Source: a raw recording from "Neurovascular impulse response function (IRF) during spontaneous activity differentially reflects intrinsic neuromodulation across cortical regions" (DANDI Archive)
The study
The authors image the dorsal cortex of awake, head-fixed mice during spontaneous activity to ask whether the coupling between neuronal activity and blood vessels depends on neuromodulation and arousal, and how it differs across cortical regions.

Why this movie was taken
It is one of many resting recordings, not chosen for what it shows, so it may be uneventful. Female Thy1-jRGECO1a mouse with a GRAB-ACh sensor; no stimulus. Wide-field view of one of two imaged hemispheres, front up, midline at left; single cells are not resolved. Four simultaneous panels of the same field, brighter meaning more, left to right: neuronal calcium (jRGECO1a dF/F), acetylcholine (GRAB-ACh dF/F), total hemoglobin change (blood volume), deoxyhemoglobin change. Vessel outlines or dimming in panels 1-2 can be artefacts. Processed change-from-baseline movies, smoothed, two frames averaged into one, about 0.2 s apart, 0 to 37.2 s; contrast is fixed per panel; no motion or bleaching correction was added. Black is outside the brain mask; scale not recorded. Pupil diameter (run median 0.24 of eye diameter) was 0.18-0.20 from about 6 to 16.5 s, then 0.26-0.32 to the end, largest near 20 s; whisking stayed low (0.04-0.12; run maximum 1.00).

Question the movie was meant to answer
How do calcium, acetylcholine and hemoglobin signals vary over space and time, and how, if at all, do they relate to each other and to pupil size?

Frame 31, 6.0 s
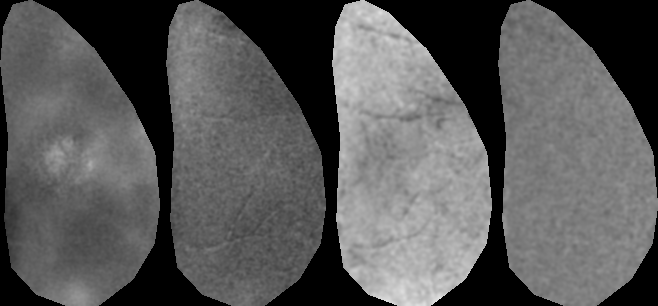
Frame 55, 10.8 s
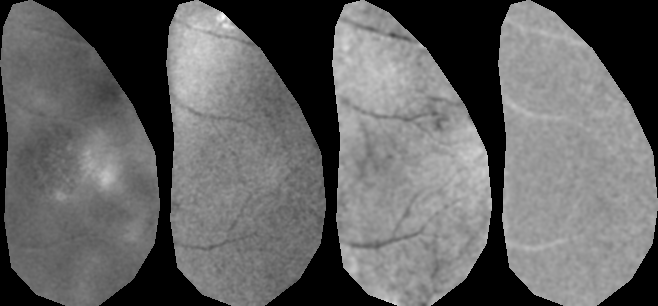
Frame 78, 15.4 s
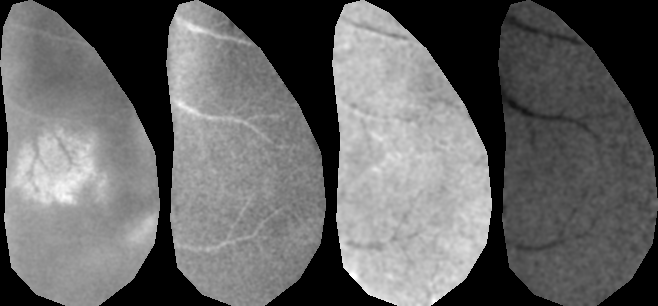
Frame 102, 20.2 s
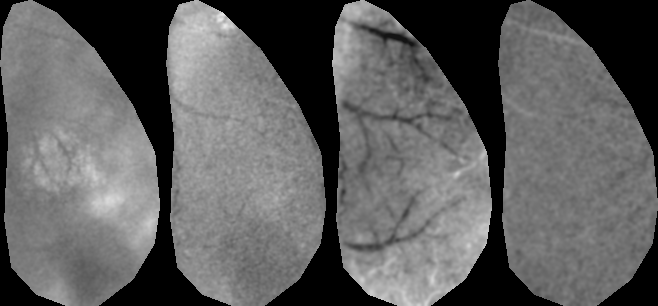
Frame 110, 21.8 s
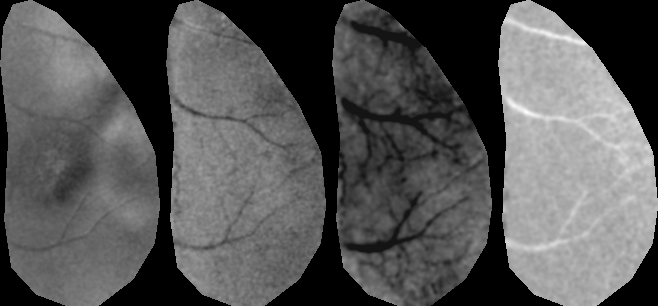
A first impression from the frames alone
Lateral neuronal flares tend to occur when frontal acetylcholine is low, the opposite of limb bursts. Seen: at 3.0, 5.2, 9.4, 12.6, 31.8, 35.0 and 36.0 s lateral or anterolateral neurons are active, the limb patch is wholly or partly silent, and the sensor is low, mostly with a distinct frontomedial trough. High-acetylcholine moments (15.8, 17.0, 23.4, 33.6 s) favour the limb patch. The arrangement occurs with both small and larger pupils. Inference: the cortex may alternate between a limb-dominated, high-acetylcholine state and a lateral, low-acetylcholine state. This goes beyond the limb-lateral competition in the summary, which was not tied to release. The whole-hemisphere correlation of about 0.86 would hide it. Exceptions: 18-20 s, when lateral foci are active with acetylcholine fairly high, and 10.8 s.

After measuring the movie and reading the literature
Lateral flares do not track low frontal acetylcholine
In this 37-second clip of a resting mouse, cortex at the side of the brain flares at low frontal acetylcholine only as often as expected from the limb area being quiet then; the limb area follows acetylcholine in all six movies checked, while a weak opposite link of the side cortex appears in one other movie and borders on chance in another.

Two results go against a flat denial. In movie 988, from the same mouse, lateral calcium keeps a negative partial correlation with frontal acetylcholine (-0.27 raw, -0.29 high-passed) after limb, visual and hemoglobin signals are removed; in 991, another mouse, the high-passed value sits at the edge of chance. The conclusion below is therefore about the main movie, with five clips as context.

The first reader saw lateral cortex active with the limb patch dark and acetylcholine low. Frontal acetylcholine is indeed low at 7 of 7 listed times and high at 4 of 4 limb times; lateral calcium is clearly raised at 3 of 7.

Across the clip, however, lateral calcium rises with frontal acetylcholine (r 0.45), only less than limb calcium (0.74). The reader said the absence of a negative partial correlation would refute the idea. For lateral cortex it is -0.08 given the rest of cortex and +0.10 given the limb; the anterolateral rim, high-passed, is just outside chance (-0.23) but inside it once limb and visual activity are removed (-0.14). Six of 14 lateral flares came with a silent limb, and there acetylcholine was low (z -0.67). But it was just as low in limb-quiet frames generally (-0.61, P 0.40), and in none of six movies were such flares significantly lower than other limb-quiet frames. The limb area follows frontal acetylcholine beyond lateral and visual activity in 6 of 6 movies, and an acetylcholine trace simulated from the limb alone reproduces the slight negative lateral value in main, though not fully in 988 and 991. The test would have found a lateral effect of 0.2 SD in main, not 0.1.

The rule also has exceptions: a limb burst at 13.2-13.6 s with acetylcholine at its floor, and lateral activity at 18-20 s with acetylcholine high.

Could processing have produced the impression? Selecting still frames from a sawtooth signal could, and a 37-s excerpt chosen for pupil change limits generality. Averaging two frames to 0.2 s could blur order. Subtracting a mean that contains the limb manufactures a negative lateral value. Clipping affects 6 frames and does not change the result. Hemoglobin regression does not change main but strengthens the negative in 988. Leak between sensors, 3-9% in a system with this pair, would push values positive.

Seen: limb calcium follows frontal acetylcholine more than lateral calcium does. Untested: cause and direction. The nearest paper opened already reports strong calcium-acetylcholine covariance; only the regional detail is left. The source paper could not be opened.

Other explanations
(a) True alternation of limb/high-ACh and lateral/low-ACh states. For: clustering finds a limb-down, frontal-and-lateral-up cluster (59 frames, ACh z -0.62) and a limb-up cluster (24 frames, +1.45); residual negatives in 988 and 991. Against: another low-ACh cluster (32 frames, z -0.86) has limb and lateral both low, a limb-up cluster (7 frames) has z -0.77, a cluster with lateral calcium raised (35 frames) has z +0.54; no extra ACh fall at limb-silent flares in any of 6 movies. About 0.15.
(b) Frame selection plus base rate: ACh is below its mean in 52% of frames; 18-20 s was already an exception. Contributes to the impression; not exclusive, about 0.5.
(c) Hemoglobin artefact: vessels show in the sensor panel, but frontal ACh correlates -0.12 and -0.15 with local total and deoxyhemoglobin, and in main four hemoglobin regressors barely matter. In 988, by contrast, hemoglobin regression strengthens the negative value. About 0.05 for main.
(d) Optical crosstalk: 3-9% jRGECO1a leak reported for this sensor pair. Lateral sensor follows lateral calcium (r 0.72; partial 0.63). Leak or local release, not separable, pushes local values positive and cannot create the low frontal frames.
(e) Phase lag: high-passed ACh-lateral correlation falls to -0.18 at +0.8 to +1.0 s, so single frames can look antiphase. Minor.

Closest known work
Nearest opened: PMC11177117 (passages): wide-field jRGECO1a with GRAB-ACh3.0 in awake mice. Same: sensor pair, high spontaneous calcium-ACh correlation in secondary motor cortex, crosstalk estimate. Differs: no limb-versus-lateral test in the passages read. What is left beyond it: only a regional detail, that frontal ACh follows limb calcium more than lateral calcium.
PMC10592480 (passages): anterior lateral frontal cortex desynchronizes from posterior cortex at low arousal in Thy1-jRGECO1a mice; no ACh sensor in passages read.
PMC10238096 (passages): cholinergic axons share a behavioural-state signal across dorsal cortex, with some heterogeneity; no calcium map of limb or lateral cortex in passages read.
PMC13251989 (passages): ACh photometry tracks pupil and face movement; no calcium map in passages read.
Lohani et al. 2022 (PMC10661869): tried, not in the open collection. Its title, heterogeneous cholinergic-neocortical coordination, suggests it is closest of all; content unchecked.

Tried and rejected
Global-mean partial: -0.23 but contains the limb. First script failed on syntax, rerun as a check. Other frontal ACh regions: four give the same result as the main one; a more posterior one (20,110) gives -0.22 given rest but +0.06 given limb. Excluding 6 clipped frames: -0.11 given rest, -0.02 given limb. Pupil split: lateral-ACh r 0.21 at small pupil, 0.54 later; among limb-quiet frames -0.14 and +0.10. Among limb-quiet frames the ACh-lateral correlation is positive in 5 of 6 movies, -0.13 in 989. Limb-silent flares of the anterolateral rim in main: z -0.08, P 0.48. Not run: full-length recordings, a sensor-free control, measured crosstalk. Region names are inferred; boxes were placed by geometry and the limb variance peak, not an atlas.

